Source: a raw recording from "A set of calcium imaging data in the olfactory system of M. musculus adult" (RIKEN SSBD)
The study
The authors use in vivo two-photon GCaMP imaging at several levels of the adult mouse olfactory system (sensory neuron cell bodies, their axon terminals in olfactory bulb glomeruli, mitral/tufted cells) and compare activity during nasal airflow and during odors.

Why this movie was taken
It is one of repeated trials at airflow rates 100, 200 and 300 in field "posterior2"; this is rate 200 (probably mL/min), trial 1. It shows olfactory sensory neuron axon terminals in glomeruli, labelled with GCaMP (variant not recorded; brighter when calcium rises). Both panels show the same 509 x 509 µm field, 1.99 µm per pixel. Left: fluorescence in gray. Right: dF/F against the mean of 0-9 s (black no change, red to yellow to white increase, blue to cyan decrease). 104 frames, 0.429 s apart, 0 to 44.2 s. Stimulus times are not recorded; onset at about 13 s is inferred from other trials of the series, and the end is unknown. A 3-frame running mean blurs timing; sniffs cannot be resolved and flicker may be aliasing. Motion and bleaching are uncorrected, and detector offset is not subtracted. The recording was not chosen for its content and may be uneventful.

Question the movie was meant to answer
Does calcium in sensory neuron terminals change with nasal airflow, and if so when and in which glomeruli?

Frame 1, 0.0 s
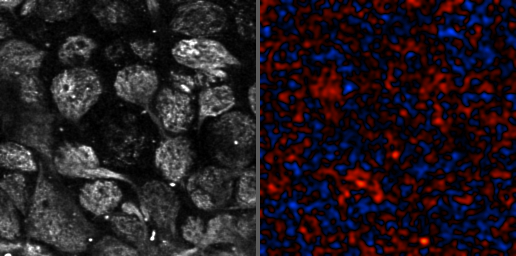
The axon terminals of olfactory sensory neurons fill these glomeruli, rounded islands of neuropil mostly some 60-100 µm across, and GCaMP inside them reports presynaptic calcium. Tapering axon bundles feed several glomeruli, while the dark gaps between them are probably occupied by unlabelled periglomerular cells, glia and vessels. From other work, each glomerulus collects axons from neurons expressing one odorant receptor. Their spikes open voltage-gated calcium channels in the terminals, driving glutamate release onto mitral and tufted cells, and local interneurons restrain that release through GABA-B and D2 receptors. Many sensory neurons also respond to mechanical pressure, apparently through the same cAMP cascade that odors use, so airflow alone might raise terminal calcium in particular glomeruli. Trace odors carried by the air could do the same.

At this moment the terminals are near their resting calcium. Changes from baseline are mostly a fine mosaic of small rises and falls that ignores glomerular borders, as expected from noise. Weak rises roughly overlap one large round glomerulus and, lower down, an axon bundle with the top of the round glomerulus beneath it, possibly spontaneous or breathing-driven input, but one frame cannot establish that. Resting brightness differs between glomeruli; this may reflect GCaMP content, axon density or depth as much as calcium, so it does not rank their activity.

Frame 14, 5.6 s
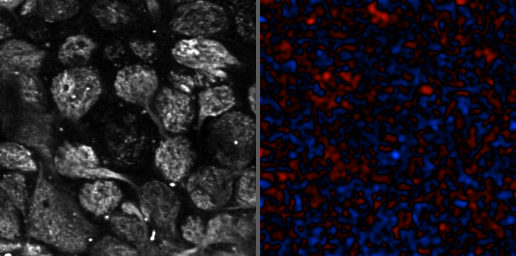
The sensory neuron terminals remain near resting calcium before the inferred airflow onset, and no glomerulus shows a sustained response. The large round glomerulus starts about 4% above its baseline, falls about 4% below it by 1.7 s, and shows patchy, weak rises at 3.9-5.6 s. Its terminals may be receiving spontaneous or breathing-linked spikes that let in small amounts of calcium, but sampling this slow could turn a regular breathing rhythm into such irregular swings, and noise remains possible.

At 0.9 s the bundle-bearing glomerulus, one farther across the field and the edge glomerulus on the opposite side dip together by 3-5%, then recover. They lie in one horizontal band of the scan, and the tissue does not shift sideways, so a momentary brightness change or focus shift explains this better than shared inhibition of the terminals. Small rises recur at 1.7 and 2.6 s across the axon bundle and the top of the round glomerulus beneath it. An airflow response would have to exceed these fluctuations, fill a glomerulus and persist.

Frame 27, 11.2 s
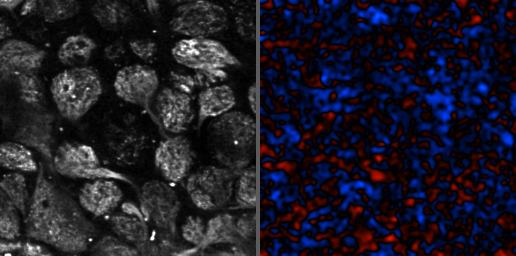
Calcium in the sensory neuron terminals appears to sag slightly before the inferred airflow onset, but much of the drop is shared across the field. Around 10.3-11.2 s the whole field dims by about 2%, and several glomeruli fall by about 5%. The large round glomerulus loses its weak rise, dips in patches by 8.6 s and remains mostly below baseline through 11.2 s. The glomerulus tapering from the upstream bundle across the field rises faintly at 8.6 s, then falls by 9.4 s and stays low. A dim glomerulus near the field edge and the lower-edge neuropil join them at 10.3-11.2 s.

Fewer spontaneous or breathing-driven spikes could let terminal calcium drift down, and presynaptic inhibition could add to this. Because dim tissue falls too, a small focus or brightness change is at least as likely.

From 7.3 s the upper rim of the round glomerulus beneath the axon bundle dims, and by 11.2 s the bundle itself brightens. The tissue does not move sideways, so a slight focus change or noise is the likelier source. That weakens the case for neural input behind the earlier rises here. No glomerulus shows an airflow-like rise.

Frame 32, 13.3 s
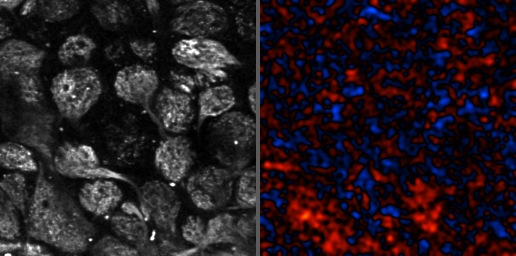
Sensory neuron terminals in two glomeruli now take up calcium, the first rise here that follows glomerular outlines. Between 12.9 and 13.3 s, dF/F climbs across much of the large triangular glomerulus and, at the same time, in the dim glomerulus beside the curve of the axon bundle. The round glomerulus between them stays mixed, as does most of the field. That selectivity, without a matching shift in tissue position, argues against movement or a field-wide brightness change.

The timing fits the inferred airflow onset, to within about a frame given the smoothing. Probably the sensory neurons feeding these two glomeruli began firing and spikes opened calcium channels in their terminals, driven by pressure or by trace odor in the air. Persistence is still untested.

The earlier sag has largely lifted: the large round glomerulus returns near baseline by 12.4-12.9 s and the bundle-fed one across the field by 13.3 s, so bleaching was not its main cause.

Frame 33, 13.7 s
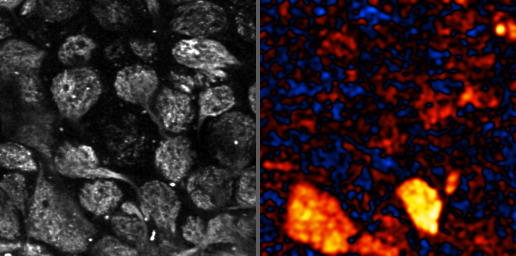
Calcium entry into the sensory neuron terminals of the two responding glomeruli has accelerated: the weak, patchy rise of 13.3 s now fills both out to sharp borders. That is what convergence predicts, since axons sharing one odorant receptor should be driven together. The glomerulus beside the axon bundle shows the larger fractional rise and is visibly brighter in raw fluorescence; the triangular one rises less. The difference could reflect firing rate, but resting GCaMP brightness also scales dF/F. The larger second step suggests calcium was still building, though smoothing blurs the true onset.

The round glomerulus between them stays near baseline, so airflow, if it is the stimulus, does not excite all inputs equally. Differing receptor sensitivity to pressure or trace odor could explain this.

A third strong input joins in this single step: a dim cluster at the far field edge jumps from baseline by about as large a fraction as the glomerulus beside the bundle. A sliver beside that glomerulus, the lower-edge neuropil beside the triangular one, and the mid-field pair also rise well beyond their earlier scatter. So the first wave of input reaches several scattered glomeruli within about a frame. Weaker rises in a few upper glomeruli are too faint to call from one frame.

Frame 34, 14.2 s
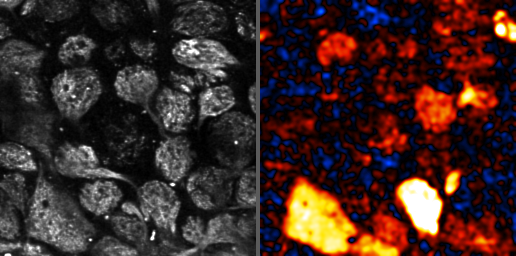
Terminal calcium is still climbing in the first responders, and sensory input now appears in more glomeruli. The glomerulus beside the axon bundle reaches the top of the dF/F scale, so its further rise is partly hidden; its raw fluorescence is about 2.5 times baseline, and the far-edge cluster has risen just as steeply. The triangular glomerulus also strengthens. Several of the faint rises at 13.7 s prove real: the small round glomerulus above the large round one fills in, as do the mid-field glomerulus beside the tapering one, its neighbour and the lower-edge neuropil. The dim central glomerulus gains a patchy rise of about 20%, well above its earlier scatter.

This spread need not mean signal passing between glomeruli, since distant ones rise while nearer ones stay quiet. Most responders have covered a similar share of their climb so far, so a common onset with weaker entry emerging later from noise explains most of the sequence. The two smallest upper glomeruli only begin to rise, which fits a slower or later input. The large round glomerulus and the one between the first responders stay near baseline, so input remains selective.

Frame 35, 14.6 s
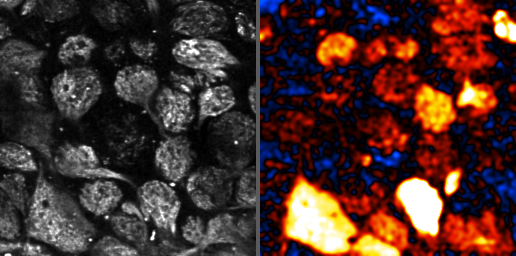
Sensory neuron terminals keep gaining calcium, and the input now reaches glomeruli that were near rest at 13.7 s. The largest gains are in the glomerulus beside the axon bundle and the far-edge cluster, mostly hidden above the dF/F scale but plain in raw fluorescence. The mid-field glomerulus brightens evenly, while its neighbour's core reaches the top of the scale. Much of the triangular glomerulus approaches that limit too. Two small upper glomeruli fill in, and the round one below them develops a weak, mottled rise matching its outline.

The first responders have risen through four successive frames, more than one brief calcium burst blurred over three could produce. The sensory neurons therefore probably keep firing, with entry through calcium channels still outpacing clearance and any presynaptic inhibition; slow GCaMP kinetics could add to the climb.

Other terminals begin to lose calcium at the same time: a glomerulus cut by the field corner and one at the opposite edge are each about 10% below baseline, about a second after the first rises. The broad dim neuropil near the corner instead rises by about 8%, and the dim central glomerulus stops climbing. So receptor-specific inputs are already splitting into sustained, brief and suppressed ones, whether pressure or trace odor drives them.

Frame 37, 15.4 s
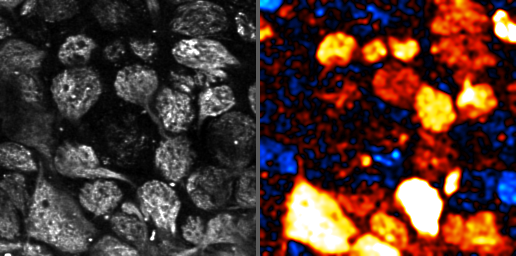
Terminal calcium is still building in the weaker or later inputs, while the strongest ones reach a plateau and the dips deepen. The three small upper glomeruli climb at both steps, the two smallest roughly doubling their rise, and the round one below them fills more evenly, so its mottled rise at 14.6 s was real input. Lower-edge neuropil also strengthens. The far-edge cluster and the glomerulus beside the axon bundle gain little after 15.0 s, and the triangular glomerulus has stopped rising, so calcium entry and clearance may be nearing balance there. The triangular glomerulus's tapering tip, probably incoming axons, rises too.

The dim central glomerulus loses its patchy rise, so its input was a burst of about a second rather than sustained drive. The large round one gains only a partial rise, up to about 9% at 15.0 s.

The dips at the field corner and the opposite edge deepen to about 20%, and the edge glomerulus above the triangular one starts to fall. Reduced sensory firing could lower calcium there. GABA-B inhibition of terminals is another candidate, but from other work it acts mostly within a glomerulus [PMC7335155], so it fits poorly where no excitation came first. A small focus shift remains possible.

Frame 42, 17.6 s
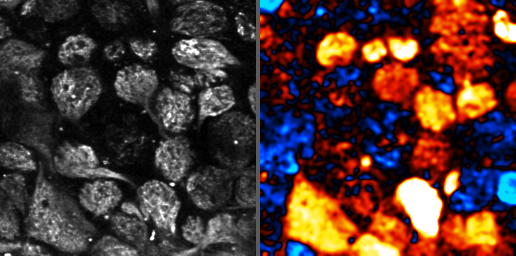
Calcium in the sensory neuron terminals is now following different time courses in different glomeruli. The triangular glomerulus, already past its peak at about 15.0-15.4 s, loses more than a third of its rise, while the two smallest upper glomeruli keep climbing by about half. The glomerulus beside the axon bundle stays off scale, but its raw fluorescence has begun to ebb. The far-edge cluster, the mid-field glomerulus and its neighbour ease as well. Such staggered behaviour argues against the stimulus simply having ended. More likely, calcium clearance now exceeds entry in the early responders, through adaptation of their sensory neurons or presynaptic inhibition.

Meanwhile the dips deepen and spread. The corner and edge glomeruli lose about 30%, two dim glomeruli next to the edge one join it, and the edge glomerulus above the triangular one falls further. On the other side, the broad dim neuropil drops to about 15% below baseline after its brief rise at onset. A rise followed by a fall in the same terminals fits adaptation or feedback inhibition within a glomerulus. Where no rise came first, reduced spontaneous firing is simpler. The tissue shifts by well under a micrometre, so lateral movement cannot explain falls this large, though focus is unmeasured. The large round glomerulus's partial rise shrinks as its upper part dips, so it was not lasting input.

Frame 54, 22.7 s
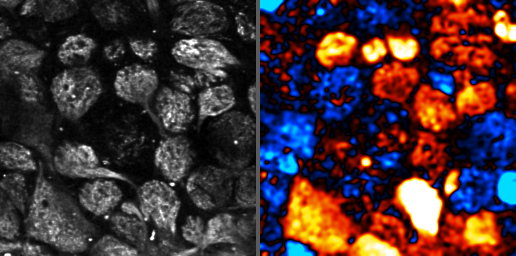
Most responding terminals still hold calcium far above rest about 9 s after the rise began, so sensory input has probably continued, but the response is slowly relaxing. The triangular glomerulus, the mid-field one and its neighbour decline gradually rather than collapse. The one beside the axon bundle remains off scale, yet its raw fluorescence slides steadily. The small upper glomeruli follow their own course: the largest holds nearly level, the smallest climbs to a late peak near 22 s, and the other eases after about 19 s. Unequal time courses suggest receptor adaptation or presynaptic inhibition of differing strength. The round glomerulus between the first responders returns close to baseline.

Elsewhere the falls become more glomerular. The corner and edge glomeruli sink further, to their lowest levels so far. The large round glomerulus is below baseline across most of its outline by 22.7 s, and a small one beneath the tapering glomerulus deepens. The dip in dim neuropil deepens until about 19.3 s, then levels off, stopping at that neuropil's edge. Reduced spontaneous firing fits, with GABA-B inhibition a weaker candidate where no excitation came first. However, the large round glomerulus also sagged before onset, so its dip need not be airflow-driven.

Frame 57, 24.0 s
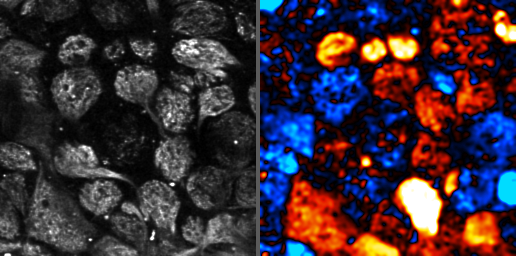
Calcium in the responding terminals is now falling in many glomeruli at once, so clearance is outpacing entry more widely than during the staggered relaxation before. The triangular glomerulus, the mid-field one and its neighbour each lose over a third of their rise in these 1.3 s, the lower-edge neuropil and the largest small upper glomerulus lose less, and the two smallest upper ones only ease. The one beside the axon bundle shows its first specks below the top of the scale at 23.6-24.0 s, and its raw fluorescence, already ebbing, now drops faster.

The losses steepen together at about 23.2-23.6 s, some 10 s after onset. Glomeruli that had peaked at different times would hardly adapt in step, so the airflow has probably ended and sensory firing has dropped, with slow GCaMP decay and smoothing softening the drop. A shared change in presynaptic inhibition is less likely but not excluded.

The large round glomerulus and the dim ones at both sides stay low or sink slightly further, so any suppression has not yet lifted. A small focus shift could contribute to this general lowering, but the larger losses in responding glomeruli favour falling calcium there.

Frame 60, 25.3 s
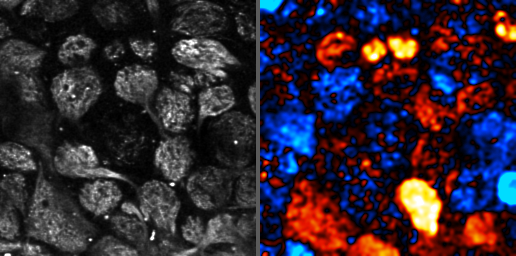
Calcium in the responding terminals keeps falling, so clearance now clearly exceeds entry even in the strongest inputs. The glomerulus beside the axon bundle drops off the top of the scale across much of its area by 25.3 s, and the far-edge cluster loses about half of its rise. The lower-edge neuropil and the largest small upper glomerulus also lose signal, and the round glomerulus below the upper group returns close to baseline. The two smallest upper glomeruli fall less, and the triangular one stops falling by 24.9 s, so decay still differs between inputs.

A decline shared this widely probably reflects reduced sensory firing after airflow ended, although adaptation or presynaptic inhibition could continue.

Suppression starts to lift at the same time. The edge glomerulus above the triangular one recovers most of its dip from 24.9 s. The deepest dips, at the field corner and opposite edge, also turn upward, although the dF/F scale bottoms out there and hides it. The dip beneath the tapering glomerulus becomes shallower. Recovery alongside falling responses argues against bleaching and ties both to one event, probably the end of airflow. However, the broader dips and the large round glomerulus remain low, so release from suppression is not general.

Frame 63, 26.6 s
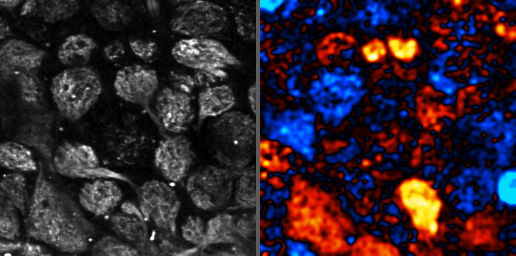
Sensory neuron terminals in one glomerulus at the field edge, just above the triangular glomerulus, gain calcium while most responders lose it. At 25.3 s it is mixed, with a dip along its inner side; the rise appears near the edge at 25.7 s, then spreads inward until the dip is gone by 26.6 s, when it stands about 15% above baseline. Probably spikes are returning after suppression lifts, perhaps as a rebound after airflow ends, though a spontaneous burst could do the same. The tissue moves far too little sideways to produce this swing, but the rise must persist to count as sustained input.

Elsewhere the glomerulus beside the axon bundle keeps declining, the two smallest upper glomeruli lose signal more slowly, and the far-edge cluster and the glomerulus near the lower corner fade, consistent with clearance exceeding entry. The triangular glomerulus stops falling and edges up, so the decay is not uniform.

The broad dips on both sides become slightly shallower, extending the recovery seen at 25.3 s, and the corner dip lifts further. The deepest edge dip still lies below the bottom of the dF/F scale and changes little in raw fluorescence, and the large round glomerulus stays low.

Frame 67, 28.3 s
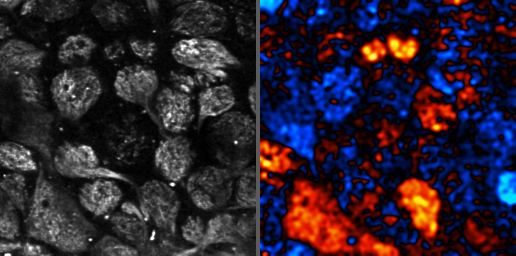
The terminals no longer relax in step: calcium keeps falling in most responders but rises or holds in a few. The glomerulus beside the axon bundle declines at every step, the largest small upper one fades to baseline, and its two smaller neighbours, slower to decay until now, lose more signal. The far-edge cluster and the glomerulus near the lower corner have nearly emptied too. Here clearance probably exceeds a reduced or absent spike-driven entry.

The edge glomerulus above the triangular one keeps and fills out the rise seen at 26.6 s, which favours real input over a brief movement. The triangular glomerulus holds its level instead of decaying, and the adjoining lower-edge neuropil strengthens slightly. Renewed sensory firing or relief from presynaptic inhibition could do this, though their shared corner leaves a local focus shift possible.

The deepest edge dip now climbs back into the range of the dF/F scale, reaching about half its earlier depth in raw fluorescence, as expected if suppression eases; the large round glomerulus remains low.

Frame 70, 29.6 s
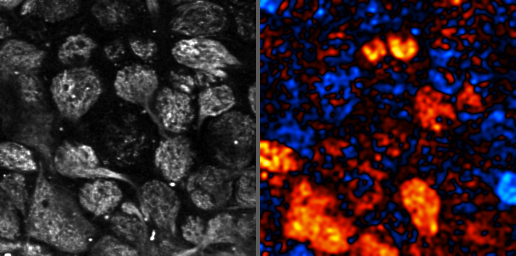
Suppression of the sensory neuron terminals is now lifting more generally. The large round glomerulus, low until now, climbs back toward baseline between 28.8 and 29.6 s, its lower half first. The dim neuropil beside it and the dim glomeruli at the opposite side recover over the same steps. The deepest edge dip eases only slightly. Resting calcium could be returning as spontaneous firing resumes or GABA-B inhibition wanes, and recovery this broad argues against bleaching as the main cause of the dips.

The edge glomerulus and the triangular one below it keep gaining calcium, so their rebound is sustained, and the mid-field glomerulus's neighbour fills in slightly. The two smallest upper glomeruli now roughly hold, while the one beside the axon bundle still eases a little.

Weak rises also appear in dim tissue between glomeruli, however, so a slow focus or brightness drift probably adds to the upward trend. The stronger gains within glomerular outlines are harder to explain that way.

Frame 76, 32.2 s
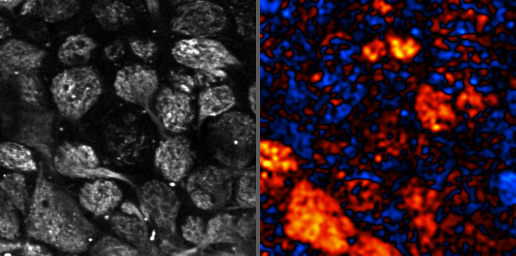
Calcium is leaving the terminals of the strongest early input while a neighbouring input stays high, so each glomerulus now follows its own recovery. The glomerulus beside the axon bundle falls at every step and by 32.2 s keeps only a patchy, weak rise, its upper end emptying first. The triangular glomerulus, the edge one above it and the lower-edge neuropil hold their rebound. The mid-field glomerulus and its neighbour also persist, with the neighbour filling slightly.

This reversal of rank is hard to explain by bleaching or uniform drift. The strong glomerulus has decayed since about 25 s with a time constant near 4 s, whereas the far-edge cluster, carrying the same sensor and rising just as high, had emptied with one near 1.5 s. GCaMP decay alone therefore cannot set the slower tail; sensory firing probably tapered off gradually there, or its terminals clear calcium more slowly. The triangular glomerulus probably still receives spikes, perhaps through receptor-specific lingering odor or relief from presynaptic inhibition; the frames cannot separate these.

The deepest edge dip becomes shallower, and the upper half of the large round glomerulus eases unevenly toward baseline, so suppression continues to lift slowly.

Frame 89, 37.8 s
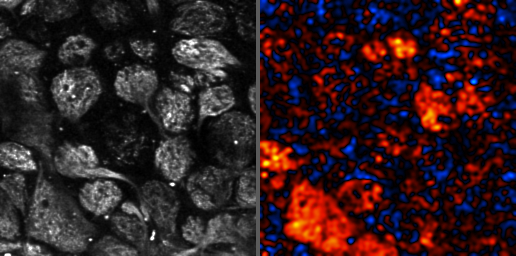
The terminals of the strongest early input are now back near resting calcium, while several weaker responders remain elevated, so the response is ending at very different times across glomeruli. The glomerulus beside the axon bundle keeps a faint, patchy rise to about 36 s, then only scattered specks by 37.8 s; sensory firing there has probably returned to its spontaneous rate. The triangular glomerulus and the edge one above it ease only slightly, and the mid-field glomerulus, its neighbour and the two small upper ones persist. Lingering odor or continued relief from presynaptic inhibition could sustain these. Baseline drift is unlikely, because the bundle-bearing glomerulus, the far-edge cluster and the largest small upper one sit at baseline at the same time.

Suppression has nearly gone: the deepest edge dip shrinks steadily to a remnant by about 35 s, and the large round glomerulus reaches baseline with weak patches above it. Slow recovery fits returning spontaneous firing or waning presynaptic inhibition.

The round glomerulus between the first responders gains a partial, ring-like rise, up to about 12% near 36 s. The axon-bundle side of its rim stays low, so a slight focus shift is as likely as late input.

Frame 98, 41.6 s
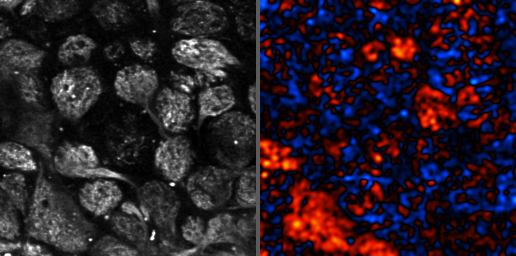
Terminal calcium is still well above rest in a few glomeruli, while most of the others stay near baseline. The triangular glomerulus and the edge one above it, the mid-field glomerulus and the larger of the two persistent small upper ones keep their outlines to 41.6 s, but each has lost roughly a quarter to two fifths of the rise it had at 37.8 s. The mid-field one's neighbour and the smaller upper one fade to patches.

From about 40.3 s, weak dips spread across glomeruli and the dim tissue between them, and the whole field dims by about 3%. A fall that ignores borders is more likely brightness or focus drift, or bleaching, than renewed suppression, and it accounts for part of the lost rise. Because the surviving rises outlast this downward trend, upward drift cannot explain them. Continued receptor-specific firing, perhaps from lingering odor, or reduced presynaptic inhibition fits better.

The partial ring in the round glomerulus between the first responders weakens, returns at 40.3 s and breaks up again. Paired thin rises and dips persist along the nearby axon bundle, as a small lasting displacement would leave, but no sideways shift accompanies the ring's comings and goings. Weak late input or slight focus changes remain open.

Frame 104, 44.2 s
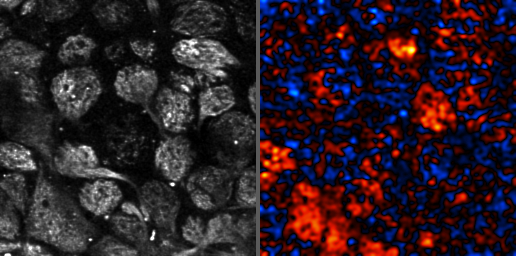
Sensory neuron terminals in a few glomeruli still hold calcium above rest as the recording ends, and one gains more. The larger of the two persistent small upper glomeruli strengthens from about 43.3 s, while its smaller neighbour fades. The mid-field glomerulus and the edge one above the triangular glomerulus hold, and the triangular one dims along one flank at 44.2 s. A late gain in one small glomerulus suggests renewed receptor-specific firing, but a spontaneous burst or local movement could do it.

The spread of weak dips seen from 40.3 s partly reverses, so it was not progressive bleaching. The ring beside the axon bundle fills again as the field recovers, without any sideways shift, so a focus or brightness change, or weak input, could cause it.

Overall, terminal calcium rose selectively near the inferred airflow onset, most strongly beside the axon bundle and in the far-edge cluster, while some glomeruli fell. Both changes turned at about 24-25 s, probably when airflow ended. Because the strongest inputs returned to rest and others stayed raised, the late activity may not be driven by airflow; the frames cannot separate pressure from trace odor.

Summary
Axons of olfactory sensory neurons expressing the same receptor converge on a glomerulus. Spikes let calcium into their terminals, releasing glutamate onto mitral and tufted cells, while GABA-B and D2 receptors can restrain entry. Until about 12.9 s the terminals stayed near rest, with only small fluctuations and a weak, field-wide sag. At 12.9-13.3 s calcium rose in the triangular glomerulus and the one beside the axon bundle, joined by the far-edge cluster and others at 13.7 s. Most peaked by 15.0-15.9 s and then ebbed, but the two smallest upper glomeruli climbed until about 19-22 s. The dim central glomerulus, the large round one and a broad dim neuropil rose only briefly, and the last two then fell. Other glomeruli fell from 14.6 s and were lowest at about 19-25 s. At about 23.2-24.5 s the responders lost calcium together, and the edge glomerulus above the triangular one recovered from its dip from 24.9 s and rose above baseline. The dips lifted at about 25-35 s. The strongest inputs returned to rest by 28-38 s, yet a few others remained elevated at 44.2 s.

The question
Yes, selectively, if airflow began at the inferred time. The triangular glomerulus, the one beside the axon bundle and the far-edge cluster rose first (12.9-13.7 s), with the mid-field pair and lower-edge neuropil; the small upper glomeruli followed. Several glomeruli at both sides fell, and the large round one dipped later. Two repeats at this rate show the same glomeruli rising and falling, with the same onset and the same turn near 24 s, so noise or chance movement cannot explain the pattern; flow probably lasted about 10 s. Single trials at 100 and 300 keep most of the pattern, with responses relaxing sooner at 100, but 300 is not uniformly stronger. Onset and offset remain inferred, and none of this separates pressure from trace odor. The late elevations need not be airflow-driven.

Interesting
1. The edge glomerulus above the triangular one dipped by up to about a fifth, then rose above baseline from about 25.7 s and stayed high. This could be rebound after suppression or an off-response. Confidence that it is real is high, because it recurs near this time in all four other trials examined; its cause is open. Repeat with logged flow offset and varied durations.

2. Calcium fell in some glomeruli while others responded, recovering over 10 s or more. The falls recur in every trial examined. GABA-B inhibition of terminals is reported to act mostly within a glomerulus [PMC7335155], so reduced sensory firing fits better where no rise came first; where a brief rise preceded the fall, adaptation or local feedback could contribute. Apply a GABA-B antagonist, image sensory neuron cell bodies, and correct focus with a calcium-insensitive marker.

3. Several of the largest fractional responses came from dim glomeruli, while many bright ones barely changed. Low resting calcium could leave more room to rise, but low GCaMP content or selection of receptor types is equally plausible, and some dim glomeruli fell. Confidence is low. Measure baseline with a ratiometric or lifetime indicator, and compare absolute fluorescence changes after offset subtraction.

